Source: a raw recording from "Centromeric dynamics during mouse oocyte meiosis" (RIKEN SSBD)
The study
Time-lapses of mouse oocytes in meiosis, made to follow SUMO, PIAS ligases, Sgo2 and PP2A at centromeres, and centromeric cohesion.

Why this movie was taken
It is one of several repeat recordings of oocytes expressing tagged SUMO2 or SUMO3 in the conjugatable (gg) form, the form that can be attached to other proteins. No drug or other treatment is stated. Left panel: fluorescence, a maximum projection of 10 planes 2.7 µm apart. Green is tagged SUMO2 ("NG" in the file name is probably mNeonGreen); magenta is not named for this set and is probably H2B-mCherry, marking chromosomes. Right panel: transmitted light, middle plane only. The field is 30 µm (0.085 µm per pixel), so only part of the oocyte is seen. There are 64 frames, about 10 min apart, from 0 to 629.8 min; 32 are missing and black. The stage at the first frame is not recorded. Whole-field jumps are probably microscope re-centring. Images are smoothed, gamma 0.8, with fixed contrast per channel; bleaching is uncorrected. Projection hides depth, and a weak channel may show mostly background.
Question the movie was meant to answer (inferred): where is tagged SUMO2 in the oocyte, including relative to the chromosomes, and does this change over time?

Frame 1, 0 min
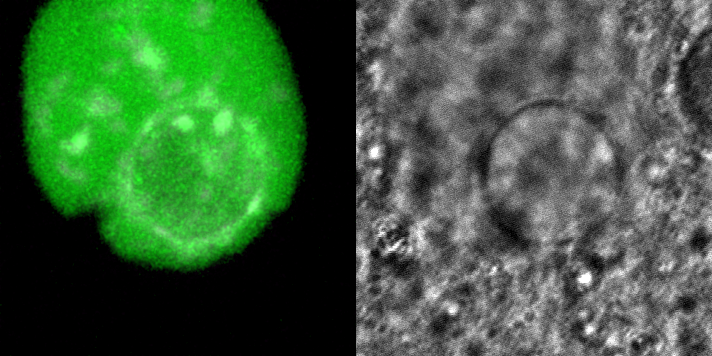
This is a fully grown mouse oocyte in prophase of meiosis I, with its large nucleus, the germinal vesicle, intact; one frame cannot show whether it is still arrested or about to resume meiosis. SUMO2 is a small protein that E1, E2 (Ubc9) and E3 enzymes such as PIAS ligases attach to lysines on target proteins, and SENP proteases remove. The gg form can be conjugated, so its signal mixes free and attached SUMO2. When Cdk1 activity rises, the envelope breaks down, chromosomes condense into bivalents and a spindle assembles; the movie asks where SUMO2 goes then, particularly around chromosomes and centromeres.

At this moment tagged SUMO2 fills a nucleus about 24 µm across, while the surrounding granular cytoplasm is nearly dark at this contrast. That fits nuclear import and retention, probably helped by conjugation to nuclear proteins. The smooth sphere within it, about 11 µm wide in transmitted light, is the nucleolus, which holds less SUMO2. A SUMO2-rich rim surrounds it, with paler patches where the probable H2B signal overlaps: chromatin wrapping the nucleolus, as in oocytes near meiotic competence, though other chromatin lies elsewhere in the nucleus. Endogenous SUMO likewise marks this heterochromatin rim, and pericentromeric heterochromatin in less mature oocytes [PMC9194678]. The brightest clumps are probably chromocentres, clustered pericentromeric heterochromatin, but no centromere marker confirms this. The nuclear edge is sharp apart from one indentation, so the envelope is still a barrier.

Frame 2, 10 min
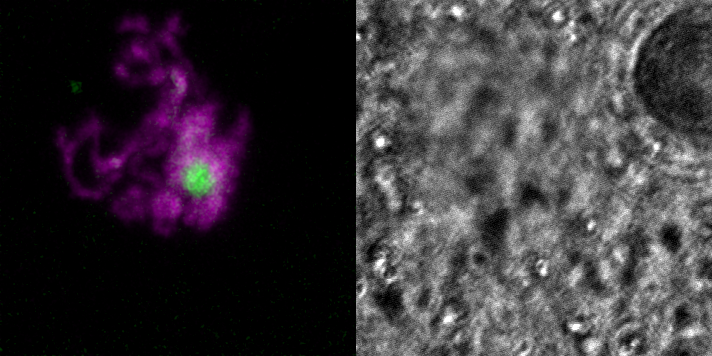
The oocyte has resumed meiosis: its germinal vesicle broke down within this 10 min interval. The SUMO2-filled nucleus and its sharp edge are gone, and neither the nuclear outline nor the nucleolus remains in transmitted light. The sudden loss fits release of soluble SUMO2 into a cytoplasm perhaps 30 times larger, where it would fall below this contrast; deconjugation may contribute. Cdk1 probably drove the disassembly of envelope and nucleolus, and the nuclear indentation may have been an early sign.

Chromatin, marked by probable H2B, now appears as looping threads and a dense mass, consistent with bivalents that are condensing but not yet separate. SUMO2 persists in a ball about 3 µm wide within that mass, near the former nucleolus, and weakly on some chromatin patches. The ball could be a nucleolar remnant or another SUMO-rich body; it is too large to be a single centromere. The patches may be pericentromeric, but no marker shows this.

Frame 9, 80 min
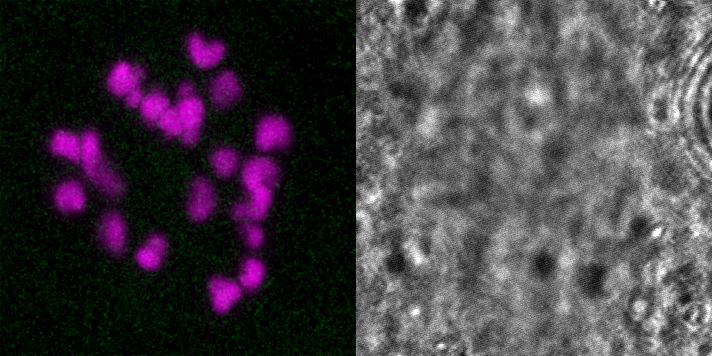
The oocyte has moved from condensing chromatin into early prometaphase I. The looping threads first shortened and thickened into compact bodies, including a ring-shaped one by 30 min that looks like a bivalent with crossovers on both arms. By 80 min, after a recording gap, the dense mass had separated into stubby bivalents, probably the full set of 20 although overlaps prevent a count. Condensin probably drove the compaction.

The bivalents now span about 21 by 24 µm, spread around a largely empty centre. In other mouse oocytes, a growing microtubule ball pushes chromosomes outward this way; here the spindle is unlabelled, so that is a guess.

The SUMO2-rich ball faded sharply by 20 min, lingered as a small spot at 30 min and is gone by 80 min, favouring a dissolving nuclear body, perhaps a nucleolar remnant. Apart from the ball, SUMO2 stayed weakly on much of the chromatin at 20 and 30 min, well above the nearly dark cytoplasm. By 80 min that contrast is lost: the cytoplasm has brightened to nearly the chromatin level, and no chromosomal or centromeric enrichment is clear. With fixed contrast, such a rise is probably diffuse cellular SUMO2 rather than detector noise alone.

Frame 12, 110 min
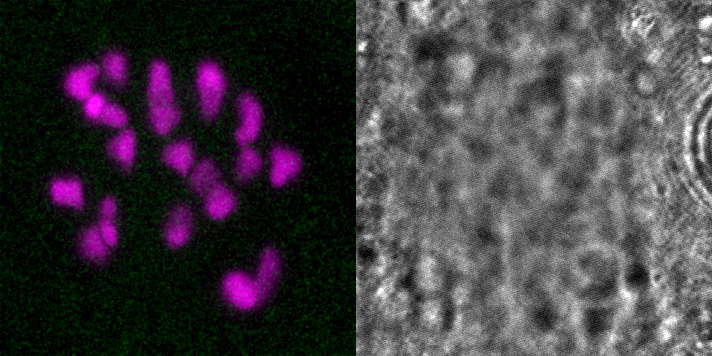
The oocyte is still in prometaphase I, with its bivalents rearranging but not gathered on a plate. The set remains about 21 by 22 µm across, yet several bivalents now lie in the middle that was mostly empty at 80 min. They may have moved inward, or they may sit above or below the centre of a rotated shell, which projection cannot distinguish. The 30 min gap also prevents following individuals.

Many bivalents now look elongated, and several share roughly the same long axis, the clearest single one being about 5 µm long. Microtubules could be starting to pull homologous kinetochores apart while chiasmata and arm cohesion hold them together. In other mouse oocytes, such stretching accompanies slow spindle bipolarization, but here any spindle axis is a guess, and tilt or overlap could mimic some elongation.

SUMO2 still shows no detectable focus on chromosomes, and its faint diffuse signal is only slightly brighter, so this rearrangement brings no visible SUMO2 recruitment to bivalents at this contrast.

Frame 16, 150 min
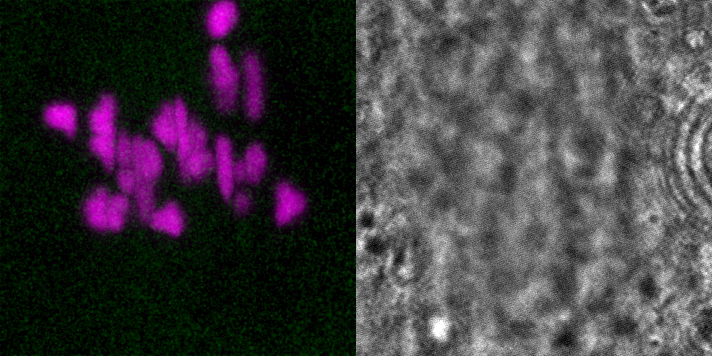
The oocyte has progressed within prometaphase I: most bivalents have gathered into a loose belt about 22 µm wide but only about 12 µm deep, instead of filling a 21 by 22 µm area. Many have stretched along nearly the same axis, across the belt, with the clearest slender one close to 6 µm long. This strengthens the earlier guess of biorientation: opposite poles of a now bipolar spindle are probably pulling homologous kinetochores apart, while chiasmata and arm cohesion resist. The spindle itself remains unlabelled.

Congression is incomplete. Three bivalents lie well off the belt toward one presumed pole, one at the edge of the field. Two of these already look stretched along the shared axis, so they may be under tension but not yet centred. The 40 min gap hides their paths.

SUMO2 still shows no clear focus on bivalents, at their stretched ends or between them, so any centromeric pool remains below detection here. Diffuse SUMO2 is not uniform, however: a faint broad band, roughly one and a half times brighter than its flanks, runs through the bivalents along the stretching axis, where granules are sparse. SUMO2 may loosely associate with a spindle there, or simply fill space that organelles have left.

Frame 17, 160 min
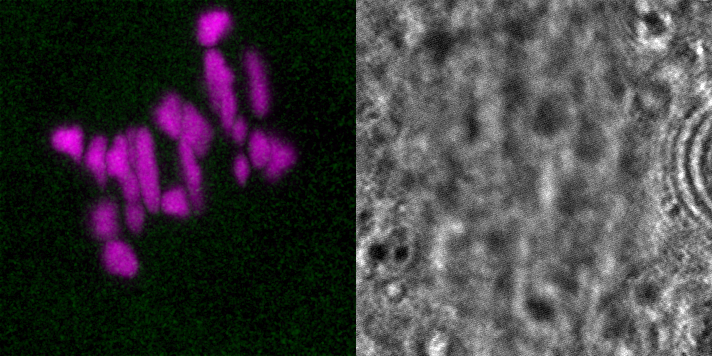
The oocyte remains in prometaphase I, with bivalents stretched further but not aligned. The longest clearly single bivalent in the belt now spans about 7 µm, up from nearly 6 µm, and its neighbours lie parallel. This supports biorientation, with pulling on homologous kinetochores resisted by chiasmata and arm cohesion, although tilt could alter apparent lengths.

Chromosome movement is not simply inward. Of two compact bivalents side by side at the belt's edge, one now apparently lies about 4 µm farther out, toward the presumed pole opposite the three earlier outliers. Meanwhile an outlying bivalent at one end of the belt seems to have joined its neighbours. Such opposing shifts fit unstable kinetochore attachments still being corrected, though identities across 10 min are inferred. In transmitted light, faint streaks parallel the stretched bivalents in a granule-poor zone, weakly supporting a spindle there.

SUMO2 still forms no visible focus at bivalent ends or along arms.

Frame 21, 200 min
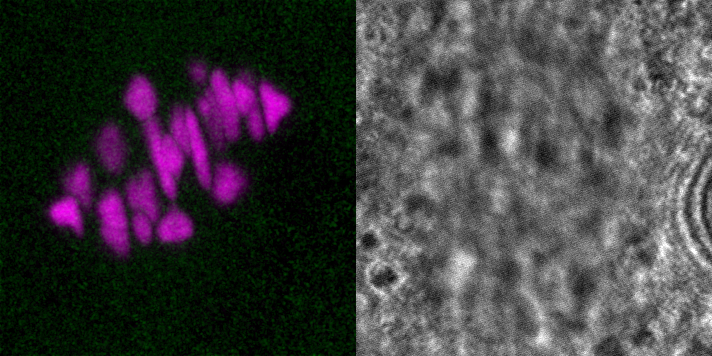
The oocyte is still in prometaphase I, but congression has advanced. The chromosome set now spans about 15 µm along the shared stretching axis, down from about 20 µm, while staying about 20 to 22 µm across. The far outliers at both presumed poles have no counterparts that far out now. They probably moved inward as kinetochore attachments were corrected, though the 40 min gap hides their paths and a tilt of the spindle could shorten the apparent spread.

The clearest slender bivalent is nearly 7 µm long, so stretching has held steady rather than increased, and chiasmata and arm cohesion still hold homologs together. Several rounded bivalents remain on either side of the middle. They may lack balanced tension, or be seen partly end-on. Granule-poor cytoplasm still surrounds the set, as a spindle would produce, but the earlier streaks are less distinct, so that evidence stays weak.

SUMO2 remains without a visible chromosomal focus, so this tightening brings no detectable recruitment.

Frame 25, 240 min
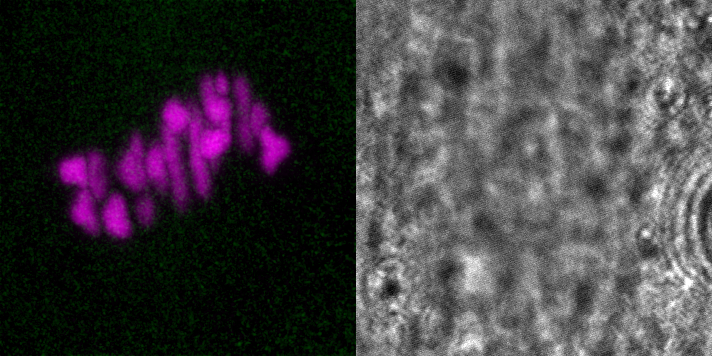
The oocyte remains in prometaphase I, with its bivalents drawn into a tighter belt. Measured across the belt itself, the set narrows from about 14 to 10 µm, and its length falls from about 22 to 19 µm. Nearly all of this came after 210 min, when rounded bivalents still lay on both sides; one of these had probably already moved inward to overlap a slender neighbour. The recording gap hides the rest, and spindle tilt could contribute. The simplest reading is continued congression, as kinetochore attachments are corrected and poleward pulls balance.

The clearest slender bivalents remain near 7 µm long and parallel, so homologs are still held together under roughly steady tension. The belt is not yet a flat plate: it runs obliquely to the stretching axis, with bivalents staggered along it.

SUMO2 still shows no focus on arms or stretched ends, so better alignment brings no detectable centromeric accumulation.

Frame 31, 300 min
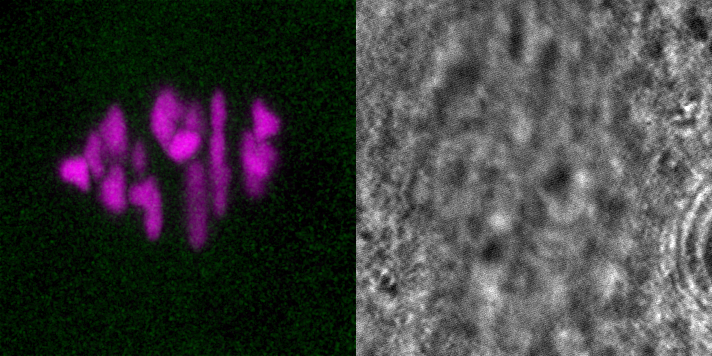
The oocyte remains in prometaphase I, its bivalents still shifting along the stretching axis rather than settling on a plate. One compact bivalent left its neighbours near the middle by 250 min, moving roughly 2 to 3 µm toward one presumed pole, and a matching compact body is back among the others by 300 min. Elongated bivalents reached out toward the opposite pole at 260 min, but none lies that far out now. Such excursions fit attachments still being corrected or an uneven balance of pulls, though the 40 min gap makes identities uncertain.

The belt has lost much of its obliquity yet is not flatter: it still spans about 14 µm along the stretching axis, so the 240 min tightening was not a steady approach to metaphase. Spindle rotation could contribute. One slender profile is about 11 µm long, but two bivalents may overlap end to end, so I would not infer greater tension. No coordinated homolog separation is visible.

SUMO2 still forms no focus on the bivalents.

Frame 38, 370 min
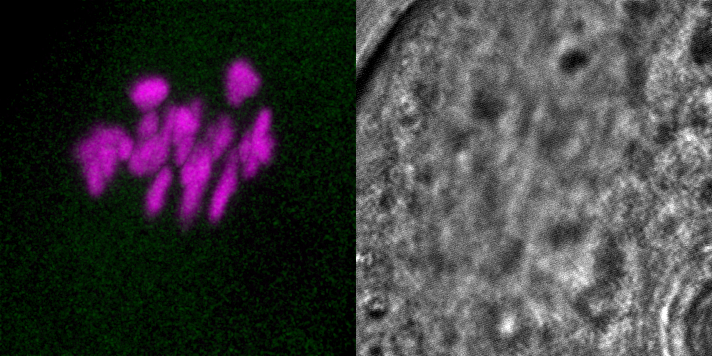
The oocyte is still in prometaphase I. Its bivalents remain stretched, but their shared axis has turned by roughly 20°, as if the spindle rotated, although rotation of the oocyte would look similar. Faint transmitted-light streaks near the chromosomes run along the new axis, and a broad band of brighter diffuse SUMO2 through the bivalents turned with it, strengthening the evidence for a spindle-shaped zone.

Congression did not hold. By 310 min a compact bivalent at one end of the belt had moved about 2 µm away from its neighbour toward one presumed pole. By 330 min the belt was the tightest in this stretch, about 10 µm deep with no clear outlier. At 370 min two rounded bivalents lie off it toward one pole, and the spread is back to about 15 µm. Both probably lack balanced attachments and left the belt after 330 min, though individuals cannot be followed across the gap. With outliers on one side only, this is not anaphase. The 11 µm profile resolved into two overlapping bivalents at 310 min, so it did not mean greater tension.

SUMO2 forms no chromosomal focus, and its diffuse signal falls to nothing outside the oocyte edge now in view, so it is cellular rather than detector noise; some autofluorescence is not excluded.

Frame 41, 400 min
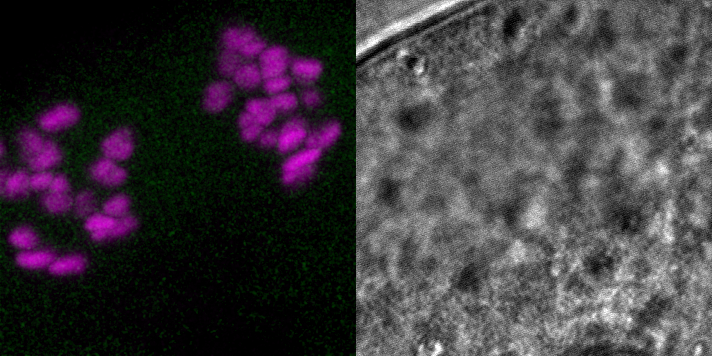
The oocyte has entered anaphase I: between 380 and 400 min its bivalents came apart into two chromosome sets, now centred about 19 µm apart. This presumably followed APC/C-Cdc20 activation, loss of Cdk1 activity and separase cleavage of Rec8 on chromosome arms, freeing homologs at their chiasmata. The elongated bivalents are replaced by short, compact bodies, as expected for dyads. In mouse oocytes, Sgo2-PP2A protects centromeric Rec8 and keeps sisters paired, but sister chromatids are not resolved here. Overlap and cropping prevent a count.

At 380 min two compact bivalents still lay off the belt, so either they aligned in the unrecorded interval or anaphase tolerated them. No chromosome clearly lags midway, and no polar body is visible. The separation axis is about 45° from the former stretching axis; the visible oocyte edge turned too, so oocyte rotation may contribute.

SUMO2 forms no clear focus on the dyads or between the sets, so segregation brings no detectable accumulation.

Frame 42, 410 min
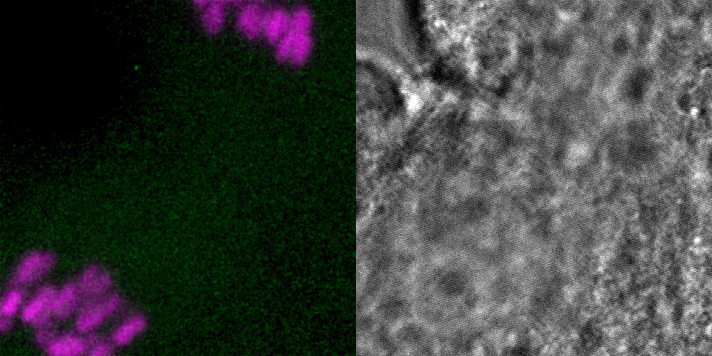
The oocyte is progressing through anaphase I, driving its chromosome sets farther apart. The gap between their facing edges has widened from about 7 to about 22 µm in 10 min. Such speed fits spindle elongation added to kinetochore-directed pulling, although a change in spindle tilt could exaggerate it. The separation axis has turned by about 30°, so the oocyte or spindle also rotated. Many dyads now lie parallel, with their long axes roughly along the separation axis, as telocentric chromosomes would when led by centromeres with arms trailing. No laggard is visible.

A notch now indents the oocyte surface on one flank between the sets, beside a granular bulge near one of them. This is probably the start of cleavage for the first polar body, but only one flank is in view.

Diffuse SUMO2 signal is modestly higher in the cytoplasm between the sets. It is too broad to call midzone recruitment, and a new position or depth could explain it. No focus forms on dyads.

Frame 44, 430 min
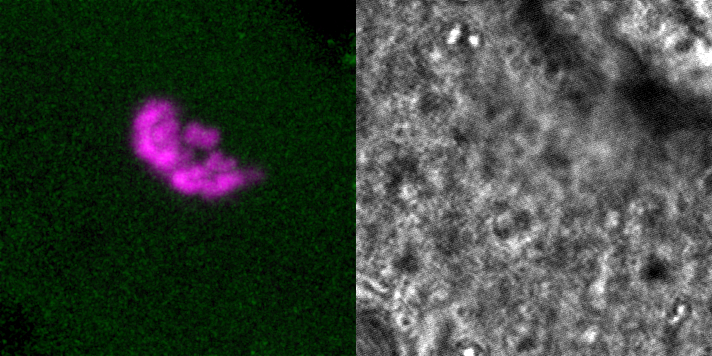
The oocyte is probably completing meiosis I, with one segregated chromosome set packed tightly together. At 410 min its dyads were distinct parallel rods. Those in view now merge into a curved mass about 12 µm long, with two dimmer lobes in its hollow. The H2B signal is also brighter, consistent with overlap and compaction. In other mouse oocytes, dyads cluster like this in telophase I and then enter meiosis II without rebuilding a nucleus. None is visible here, and which set this is remains uncertain.

The sister set is out of view, probably because the field or oocyte moved, so its absence does not mean the sets rejoined. A dark cleft in transmitted light now separates the cytoplasm from a granular body, which could be the first polar body. SUMO2 signal is largely absent at that corner apart from a small patch at the field edge, so completed extrusion is unproven.

SUMO2 has returned weakly to the chromosomes: over the densest part of the packed mass it is roughly 30% brighter than in nearby cytoplasm, the first chromosomal excess since early condensation. Equally bright H2B carried no such excess in prometaphase I, so bleed-through is unlikely. Falling Cdk1 activity may allow new conjugation or binding, although compaction alone would also concentrate a thin coat. Fixed mouse oocytes show SUMO-2/3 on anaphase I chromosomes [PMC11496499].

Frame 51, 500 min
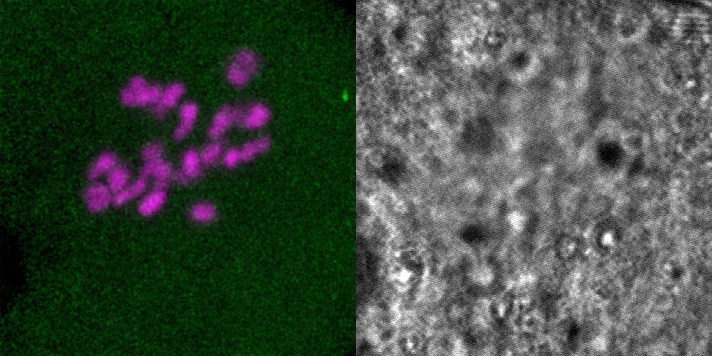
The oocyte has entered meiosis II and is probably in early prometaphase II. One chromosome set stayed packed in a mass about 10 to 12 µm long through 450 min, had begun to open into clumps by 490 min, and now spans about 20 µm as mostly separate short bodies. Their number looks compatible with 20 dyads, though overlap prevents a firm count. Some are two-lobed, as paired sisters would be, but sister chromatids are not clearly resolved. New microtubules probably spread the dyads as Cdk1 activity recovers; a granule-poor zone around them fits a forming spindle. They are not yet aligned.

SUMO2 on the packed set kept rising, to roughly 60% above nearby cytoplasm at 450 min and strongest along one side. It fell to under 10% as the mass opened at 490 min and is gone from the dispersed dyads at 500 min. The excess therefore accompanies packing between the divisions, as a transient coat or through overlap of chromosomes. It follows the chromatin, and no SUMO2-filled compartment formed around it in the recorded frames, supporting direct passage between divisions without a nucleus, although 450 to 490 min is unrecorded.

At 440 min a compact SUMO2 patch, several times brighter than the cytoplasm, lay beyond the cleft at the field edge. Sibling oocytes show a similar body in the cleft beside the polar body, so it may be a remnant of division rather than polar body cytoplasm.

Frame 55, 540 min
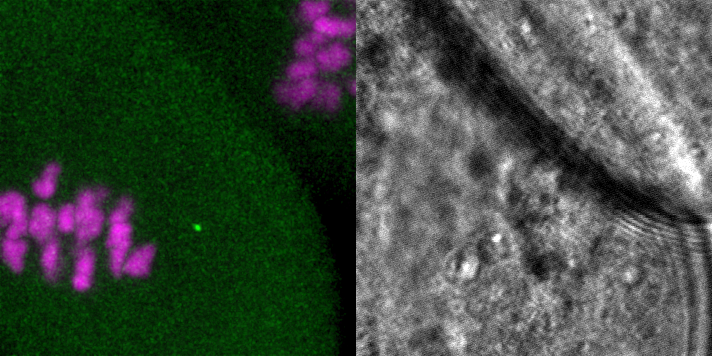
The oocyte is in prometaphase II, approaching metaphase II, with its dyads being gathered into a belt. At 510 min they were still scattered over about 12 by 17 µm; by 540 min most lie in a row about 8 to 9 µm deep, cut off at the field edge. Several now look like parallel rods across the belt, as expected if opposite poles pull on sister kinetochores while centromeric cohesion holds them together. One body lies off the belt, so congression looks incomplete. The gap hides the paths, and rotation may exaggerate the flattening.

A second chromosome set is now visible beyond a cleft at the oocyte edge. This strongly supports completed first polar body extrusion. Its chromosomes remain compact but clustered, with no belt evident in the part in view.

SUMO2 shows no clear enrichment on either set. A bright spot about 0.6 µm wide lies several micrometres from the belt, so it is not centromeric; it could be a SUMO-rich aggregate or an autofluorescent granule.

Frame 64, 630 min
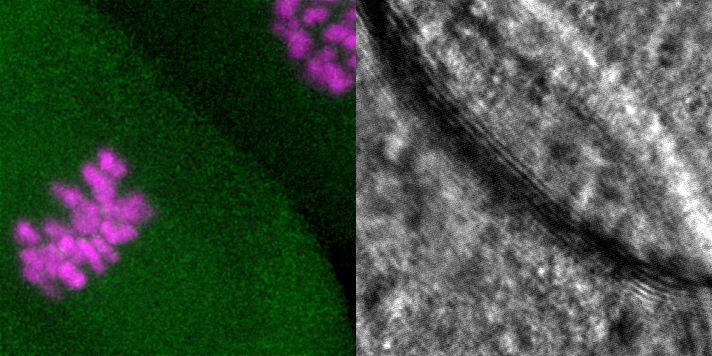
The oocyte is at or near metaphase II, with its dyads held in one belt about 13 by 9 µm. The body that lay off the belt has no clear outlying counterpart by 570 min, although a few dyads at 630 min still project from one face. No sister separation is visible, which fits the Emi2-dependent arrest known in mouse eggs, but the recording ends too soon to prove arrest.

The belt turned by roughly 50°, beginning between 560 and 570 min and mostly finished by 600 min, while the nearby oocyte edge barely turned. The unlabelled spindle therefore probably rotated inside the cytoplasm, leaving its inferred axis roughly parallel to that edge, as in other metaphase II oocytes.

The polar body's chromosomes loosened by 570 min and are clustered again, without a belt.

The SUMO2 spot shifted by 560 min and is gone by 570 min; a dimmer one appears elsewhere at 600 min, so such bodies are mobile or transient. Diffuse SUMO2 is about 40% brighter than at 540 min, perhaps from continued synthesis or a depth change. It is highest in a broad zone around the belt, about 20% over cytoplasm farther out, but only slightly higher over dyads than between them, so this is at most weak chromosomal enrichment, with no centromere-like focus.

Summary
A mouse oocyte makes an egg through two divisions without rebuilding a nucleus between them: homologs part in the first, and sister chromatids stay paired until after metaphase II. At 0 min this oocyte still had an intact nucleus, filled with tagged SUMO2. By 10 min the envelope and nucleolus had broken down, and most of the signal had dispersed.

Chromatin condensed into bivalents, which were separate by 80 min. They stretched along a shared axis from about 110–150 min, consistent with biorientation on an unlabelled spindle. Congression was uneven: the belt was tight at 330 min, but two bivalents lay off it at 370–380 min. By 400 min homologs had separated, and by 410 min the facing edges of the two dyad sets were about 22 µm apart.

One set packed tightly by 430 min, gained SUMO2 until at least 450 min, and reopened by 490–500 min without a visible nucleus. A second set beyond a cleft at 540 min strongly supported polar body extrusion. By 630 min the oocyte was at or near metaphase II, its dyads in one belt.

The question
The movie answers the question partly. SUMO2 changes from nuclear to diffuse, with a temporary return to chromosomes between divisions. At 0 min it fills the nucleus, with a rim around the nucleolus and bright clumps that overlap probable H2B. At 10–30 min a shrinking ball and a weak signal on chromatin remain; neither stands out at 80 min. From 80 to 400 min there is no clear focus on bivalents or dyads, but from about 150 min a faint broad band follows the stretching axis and turns with it, either loosely spindle-associated or filling organelle-poor space. Over the packed dyads SUMO2 exceeds nearby cytoplasm by roughly 30% at 430 min and 60% at 450 min, and this excess is gone by 500 min. Around the metaphase II belt it is broadly higher by about 20%. Diffuse signal rises through the movie, to about three times its 300 min level, perhaps from continued synthesis; depth is uncontrolled.

The movie does not settle centromeric SUMO2. There is no centromere marker, fixed contrast suits the bright nucleus, and free and conjugated SUMO2 look alike. Fixed mouse oocytes show endogenous SUMO-2/3 on chromosomes in both meiotic metaphases [PMC11496499], so weak pools may be hidden here by diffuse signal.

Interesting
1. A SUMO2-rich ball outlasts nuclear breakdown, fading sharply by 20 min. In a sibling oocyte first recorded after nuclear SUMO2 had dispersed, SUMO2 still filled a nucleolus-like sphere and later a small spot, which favours a nucleolar remnant. Its presence is fairly certain, its identity is not. Test: image every minute with a nucleolar marker, and inhibit SUMO conjugation.

2. SUMO2 collects on the packed chromosomes between the divisions and leaves as they disperse. Sibling SUMO2 and SUMO3 oocytes show a similar excess on packed sets, and equally bright H2B earlier shows none. Confidence that it is real is fairly high; whether it is conjugation, binding or simple crowding is open. Test: compare non-conjugatable SUMO2 and free mNeonGreen, with a conjugation inhibitor added at anaphase.

3. Two bivalents lay off the belt at 380 min, yet homologs had separated by 400 min. The checkpoint may have tolerated them, as reported for misaligned bivalents in mouse oocytes [PMC3898714], or they aligned in the gap. Confidence is low. Test: image every minute with kinetochore, Mad2 and securin reporters, then count chromosomes in the egg.

